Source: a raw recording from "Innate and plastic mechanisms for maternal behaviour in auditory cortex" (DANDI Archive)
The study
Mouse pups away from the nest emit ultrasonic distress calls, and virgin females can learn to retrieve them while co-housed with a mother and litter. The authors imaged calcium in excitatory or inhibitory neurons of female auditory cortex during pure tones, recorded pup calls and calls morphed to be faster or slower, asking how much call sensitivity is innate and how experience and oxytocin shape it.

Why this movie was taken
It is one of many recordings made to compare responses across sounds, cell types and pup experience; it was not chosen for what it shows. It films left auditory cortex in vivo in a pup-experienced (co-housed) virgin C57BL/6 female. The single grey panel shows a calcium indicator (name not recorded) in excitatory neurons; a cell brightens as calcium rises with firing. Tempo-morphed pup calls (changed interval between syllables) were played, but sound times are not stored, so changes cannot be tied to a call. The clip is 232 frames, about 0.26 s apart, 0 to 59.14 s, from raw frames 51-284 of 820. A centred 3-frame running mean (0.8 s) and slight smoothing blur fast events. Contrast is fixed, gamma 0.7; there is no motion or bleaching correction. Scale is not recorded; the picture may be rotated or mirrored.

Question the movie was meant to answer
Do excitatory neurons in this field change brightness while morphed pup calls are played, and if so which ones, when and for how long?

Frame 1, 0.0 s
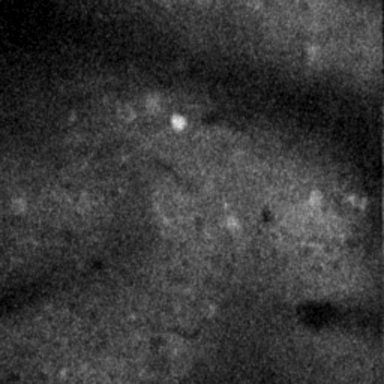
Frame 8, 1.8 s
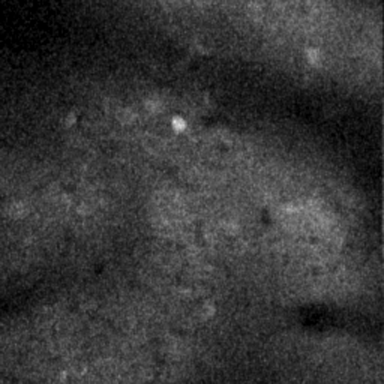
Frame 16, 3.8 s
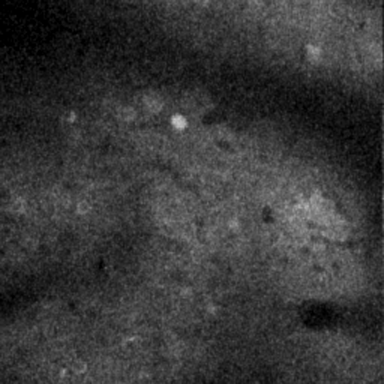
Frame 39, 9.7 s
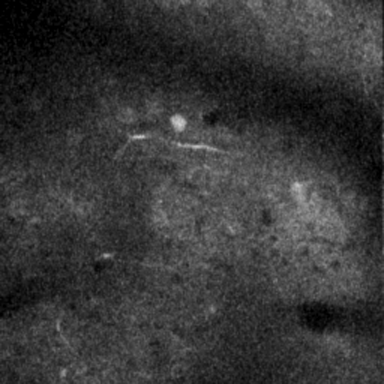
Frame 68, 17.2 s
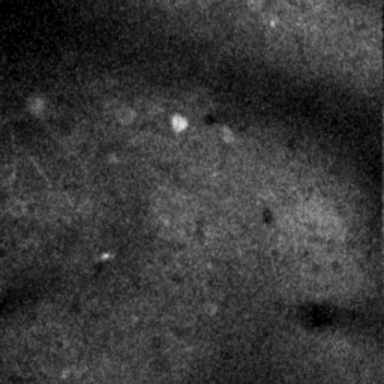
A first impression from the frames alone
Many local events seem to recur about 29 to 31 s later in roughly the same order. Seen by comparing the contact sheets: central body and patch cell bright at 0 s and again at 30 s; soma across the vessel at about 2.5 to 5 s and at 32 to 35 s; modest rise of the brightest soma with the pointed cell at 6.7 s and at 37.1 to 37.6 s; long process, aligned segment, lower-left spot and patch-edge cell at 9.7 s and at 40.5 to 41 s; short process beside the soma and a neurite near the central capillary at 13.3 s and at 42.2 to 43.8 s; thick process and the segment below it at 21.5 to 21.8 s and at 50.7 to 51.2 s; lower-left spot at about 22.8 to 23.6 s and 52.2 s; neurites across the vessel at 25.3 s and 54 s. Inference: if the morphed calls were played in a repeating fixed order, each cell would fire at its own phase, and a stimulus cycle could be recovered without stored sound times. Staggered activity that looks spontaneous would then be partly sound-locked. A slow arousal rhythm or chance pairing of frequently active elements could do the same. Against it: the large bursts at 38.9, 50.9 and 57.5 s have no large partner 30 s earlier, and the 15.9 s soma transient, the far-left soma at 17 s and the patch-edge plateau at 18 to 22 s have no clear partner later. The 28.4 s event has not repeated by 59.1 s.

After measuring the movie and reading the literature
A quarter of flashes recur 30 seconds later
In this one-minute recording of mouse hearing cortex, 19 of 71 early flashes of cells and fibres were followed by a flash of the same element about 30 seconds later, more than the roughly 7 expected, but this is seen for one cycle only and is missing from another recording of the same cells.

First, what counts against the idea. The recurrence does not repeat in any of five other movies, including one of the same cells hearing the same class of sounds, where 4 of 60 early events are paired and 4.0 are expected. The deciding test, alignment to sound times or to the remaining 588 raw frames, cannot be run from this file.

Within this clip there is a real but partial excess. Of 71 early events, 19 have a partner in the same element 29-31 s later, in 17 of 41 clusters; shuffling element identity gives 7.3±2.4. About three quarters of early events are unpaired, so the reader's 'many events' is too broad. Several named pairs are visible, such as the soma across the vessel and the short process; others are poor, such as the long process that fires once early and six times late. The reader's named elements by themselves do not exceed a circular-shift test (p about 0.2), although that test keeps each element's own intervals and so has little power.

The 29.7-s lag is the best of 131 lags: corrected p=0.033 by interval shuffling and below 0.003 by reordering 5-s blocks. Five of six early segments agree on 29.4-31.0 s. But only four of nine analysis settings reach p<0.05, large events alone do not show it, dropping ten clusters moves it, and the pixel-level test gives p=0.087. The sister recording yields an equal consensus at 10.5 s and a stronger pixel peak at 16.6 s. Such peaks at arbitrary lags seem common in this tissue.

Could the data handling have made it? There are no repeated frames and no bleaching. Three-frame averaging only blurs by 0.8 s. The excerpt holds a single cycle and was flagged because of this pattern, so selection could produce it. Sideways frame shift also recurs weakly at this lag (0.33).

A fixed sound cycle would give element-specific order, but predicts recurrence in the sister recording, and no 113-121-frame cycle aligns the two. A global arousal rhythm would not by itself keep element identity. I favour one-off pairing of slowly alternating groups (about 50%), then sound order (25%), slow state (18%) and motion (7%); these are judgements. The cause is untested.

The record has no schedule and the paper could not be opened. The nearest opened work, PMC3689151, concerns millisecond sequences in hippocampal slices. I found no 30-s counterpart in auditory cortex, but one unreplicated clip does not establish one.

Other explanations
1) Sounds in a repeating fixed order of about 30 s (about 25%). For: predicts element-specific recurrence. Against: 4 of 60 (chance) in the same field with the same sound class; no cycle of 113-121 frames aligns the two recordings (z -1.25 to 0.62; a check, assumes both started the schedule at raw frame 1); no consistent 5.12-s trial clock (0.086 against 0.055 expected in main, 0.070 against 0.062 in 529; several periods scanned, the highest being 24 frames in main and 16 in 529, uncorrected). Only a schedule reshuffled per recording escapes. The needed test, aligning to sound times, cannot be run.

2) Slow arousal or infraslow state (about 18%). For: frames at 0-8 s and 30-37 s resemble each other as blocks, and population onsets have a lag peak of about 0.48 near 29 s. Against: element identity matters, so one global gain is not enough, though alternating states recruiting different cells would fit. No state record.

3) Motion or focus recurrence (about 7%). For: x-shift autocorrelation 0.33 at that lag. Against: shifts of about 2 px or less, registered, local contrast used, transients decay over seconds like calcium. Depth movement was not measured.

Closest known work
Nearest opened: PMC3689151 (passages). Same: repeating order among imaged cells tested against identity-shuffled surrogates; it cites work disputing such repeats (Mokeichev 2007, not opened). Differs: hippocampal slice, millisecond scale, many repeats. What is left as new is only a possible 30-s, element-specific recurrence in auditory cortex, from one clip. PMC12685297 (passages): repeated sounds recruit varying ensembles in mouse auditory cortex, tones in random order; no long-lag sequence. PMC13321355 (passages): cites the source for pup-call plasticity; no sequence. PMC8387235: only cites the source in the passage returned. PMC8853659 and PMC7758730 (abstracts only): arousal and state fluctuations; no element-specific 30-s order.

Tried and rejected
- Independent circular shift: no main-movie peak (p 0.19-0.28). It did give uncorrected window hits in the tone movie (p 0.000-0.013) and one in rec_15980584 (p=0.003, gone after population subtraction). Not decisive either way, because it preserves each element's own recurrence.
- 20-frame (5.12 s) trial clock guessed from recording lengths: not supported.
- Fixed-cycle alignment of the two same-field recordings: no support. A check's autocorrelation of the cross-lag curve was about 0.4 near 113-121 frames for levels and about 0 for onsets; not significance-tested.
- Whole-population burst autocorrelation: about 0.48 near 29 s here, but about 0.4-0.45 at 23-24 s in three other movies, so not special.
- Duplicate or spliced frames and bleaching: excluded.

